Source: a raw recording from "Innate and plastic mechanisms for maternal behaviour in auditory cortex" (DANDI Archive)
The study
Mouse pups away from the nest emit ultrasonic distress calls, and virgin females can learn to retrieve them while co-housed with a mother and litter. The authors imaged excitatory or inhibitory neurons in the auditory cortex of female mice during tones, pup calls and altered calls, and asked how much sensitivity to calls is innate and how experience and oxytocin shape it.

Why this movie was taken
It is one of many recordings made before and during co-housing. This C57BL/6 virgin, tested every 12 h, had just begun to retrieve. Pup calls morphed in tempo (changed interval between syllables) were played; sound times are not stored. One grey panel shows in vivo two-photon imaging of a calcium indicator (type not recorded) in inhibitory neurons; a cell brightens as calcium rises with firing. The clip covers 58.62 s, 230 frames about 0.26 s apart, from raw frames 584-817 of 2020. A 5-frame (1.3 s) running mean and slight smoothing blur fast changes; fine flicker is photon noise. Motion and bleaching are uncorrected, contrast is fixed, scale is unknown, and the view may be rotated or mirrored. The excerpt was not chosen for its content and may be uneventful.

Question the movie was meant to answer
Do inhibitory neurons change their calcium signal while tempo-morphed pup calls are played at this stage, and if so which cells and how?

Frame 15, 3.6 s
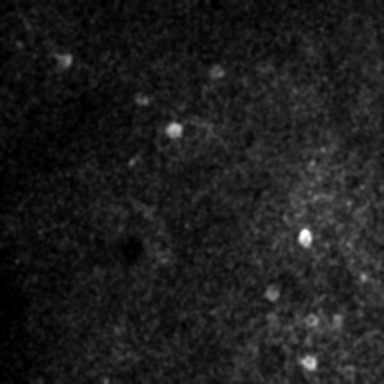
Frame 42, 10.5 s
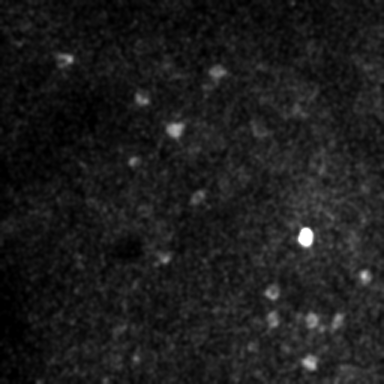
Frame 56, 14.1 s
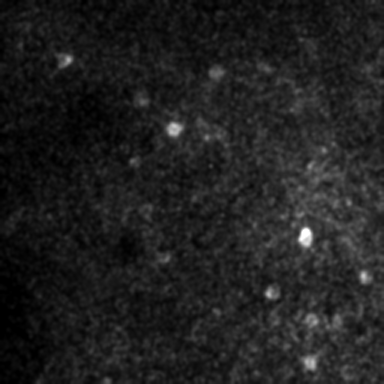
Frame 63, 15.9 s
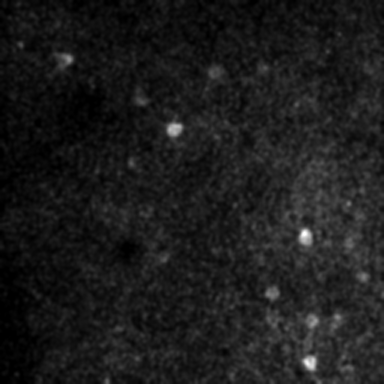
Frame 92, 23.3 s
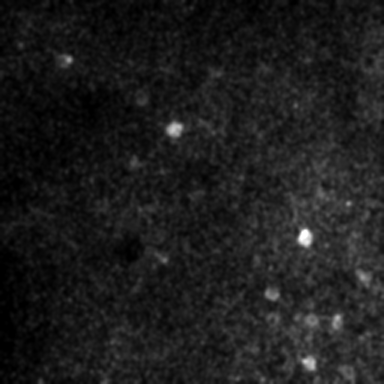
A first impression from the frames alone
Interneuron neuropil answers a cycle of about 10 s while most labelled somata do not. The same mesh and neurite light up in six brief events peaking near 4.3, 14.6, 24.8, 35.6, 45.8 and 55.6 s, and only the lowest bright soma joins most of them. The strong upper soma and ring cell stay nearly flat. A repeating sound is the likeliest trigger, but this is inference because sound times are missing. If the processes belong to the visible cells, their dendrites receive sound-driven input that rarely becomes somatic calcium. If they are axons from out-of-plane cells, a different interneuron class is being heard. Either reading would matter for studies that subtract neuropil as contamination.

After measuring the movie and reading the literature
Interneuron fibres follow a likely sound clock
In one field of one mouse's hearing cortex, most fine processes of inhibitory neurons that we sampled brighten on a 10-second cycle, probably driven by played sounds, while only a few of the 17 visible cell bodies clearly do.

Whether sound drives this signal, and whose processes carry it, could not be tested: there is no sound log, no silent control and no tracing. What follows is one field in one mouse.

The first reader saw fine processes and a curved neurite light up six times about 10 s apart. Six of six events are real. They peak 2-4 frames after raw frames 600, 640, ... 800, a 40-frame cycle. The neurite rises 41-111% each time, against 2% at the half-cycle, without a rise in in-plane motion. Three other neuropil rises, at 9, 30 and 42 s, are off the cycle and leave the neurite flat.

The recording lengths available are all multiples of 40 frames plus 20. Using that anchor, the mesh rises in 6/6, 4/5 and 5/5 slots of three recordings of the field, including one with pitch-shifted calls. Pooled p is 0.0015 for the neurite; no single movie is convincing on phase statistics alone. A played sound is the most economical cause.

I then compared processes with cell bodies by one test. Of 120 spots chosen on the mean image alone, 73 respond, against 3 of 17 somata, at the usual 0.7 local subtraction. Without subtraction it is 94/120 against 9/17; with full subtraction 54/120 against 2/17. So processes exceed somata whichever way it is done, but 'most somata do not respond' holds only after subtraction, and the brightest soma is clipped. The spots are concentrated on the right of the field (54/68 against 19/52).

The processes are a fixed set. The soma-masked map repeats across recordings (r=0.29-0.37; 0.19-0.29 after removing brightness) and is unrelated to the off-cycle rises (at most 0.04). Scattered light adds a haze: a vessel mask also rises.

The neurite hardly tracks the neighbouring upper soma (r=0.12) and correlates best with the distant low soma (0.41-0.70), which may be shared drive. A cell and its branches flare together in the pitch movie. I favour mostly out-of-plane cells, but dendrites of visible cells are not excluded.

Three movies of two other mice show no convincing lock. Visual-cortex neuropil is already known to respond more reliably than somata (PMC5519560). What is left as new is the inhibitory-only, process-resolved case; the source paper could not be opened. If confirmed, somatic masks with neuropil subtraction would discard part of a real inhibitory signal.

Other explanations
1. Dendrites of visible cells with sound input that rarely reaches the soma (about 20%). For: the neurite flanks the upper soma, which responds weakly (0.09 overall, 0.18 in one movie). Against: event sizes barely covary (r=0.12) and full-trace r is 0.09-0.27. No link was traced, so it is not excluded.
2. Whole-cell activity of responsive visible somata such as the low one (about 20%). For: low soma full-trace r with the neurite is 0.41-0.70, the best of 17. Against: it is about 250 px away and nothing joins them; this can equally be shared drive.
3. Apparent soma silence made by subtraction (partly true). Passing somata rise from 3 to 9 of 17 without subtraction. Processes still exceed somata at each factor tried (94/120 vs 9/17, 73/120 vs 3/17, 54/120 vs 2/17). Clipping and weaker calcium change per spike in interneuron somata also hide responses.
4. Sound-triggered movement, arousal or axial shift (about 5%). In-plane shift does not rise at events (mean -0.30 px) and off-cycle rises recruit another pattern. Axial motion and startle were not tested.
5. Scanner or trial artefact (about 3%). Response size varies by slot and place, and one slot fails.
6. Scattered light: partly true, a vessel mask also rises 0.18 on average. It does not give ring-corrected spots or repeatable fine maps.
7. Spontaneous rhythm (under 3%): the phase agrees with the frame count in three separate recordings.

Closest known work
Nearest, opened: PMC5519560 (passages). In visual cortex, neuropil responds to gratings more strongly and reliably than neighbouring somata. Same: reliable evoked neuropil, weaker somata, subtraction concerns. Left as new: inhibitory-only labelling, auditory cortex during calls, and individual processes that repeat across recordings rather than patches.
PMC6338468 (passages opened): neuropil of one interneuron class (striatal cholinergic) reads out the population; in slices back-propagating spikes, not synaptic input, gave visible dendritic calcium. Different: striatum, no sensory clock.
PMC6664352 (passages opened): review; calcium change per spike is about 50% lower in PV and SST somata, which matters for 'silent' somata.
PMC6544434 (passages opened): sound responses of inhibitory neurons in visual cortex, with 0.7 neuropil subtraction; somata only.
PMC6428725 (abstract only): dendritic calcium in hippocampal interneurons.
PMC4460767 (abstract only): sensory responses of VIP cells in visual and auditory cortex.

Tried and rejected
A 20-frame (5 s) cycle suggested by peaks at 9, 30 and 42 s: rejected (half-phase neurite 0.02, mesh 0.01; fold R2 0.28 against 0.56). Motion: not raised at the six events, possible for 42 s. Insensitive nulls: mesh-sized additions are detected. Tracing the neurite to the upper soma: inconclusive. Single-movie peak clustering: not significant (p=0.21, 0.07, 0.07). NV33 and NV41: neuropil phase ranks 5, 15, 36 of 40; peak clustering p=0.24 and 0.68 for NV33, no peaks passing threshold for NV41; heavier smoothing in NV41 makes that absence weak.
Processing: the 5-frame mean and smoothing widen events and weaken phase tests, but cannot create a 40-frame cycle anchored to the frame count, and the 3-frame-mean recording shows it more clearly. There is no projection. The excerpt covers 234 of 2020 frames, so the rest of the run is unchecked; fixed contrast clips the brightest somata.

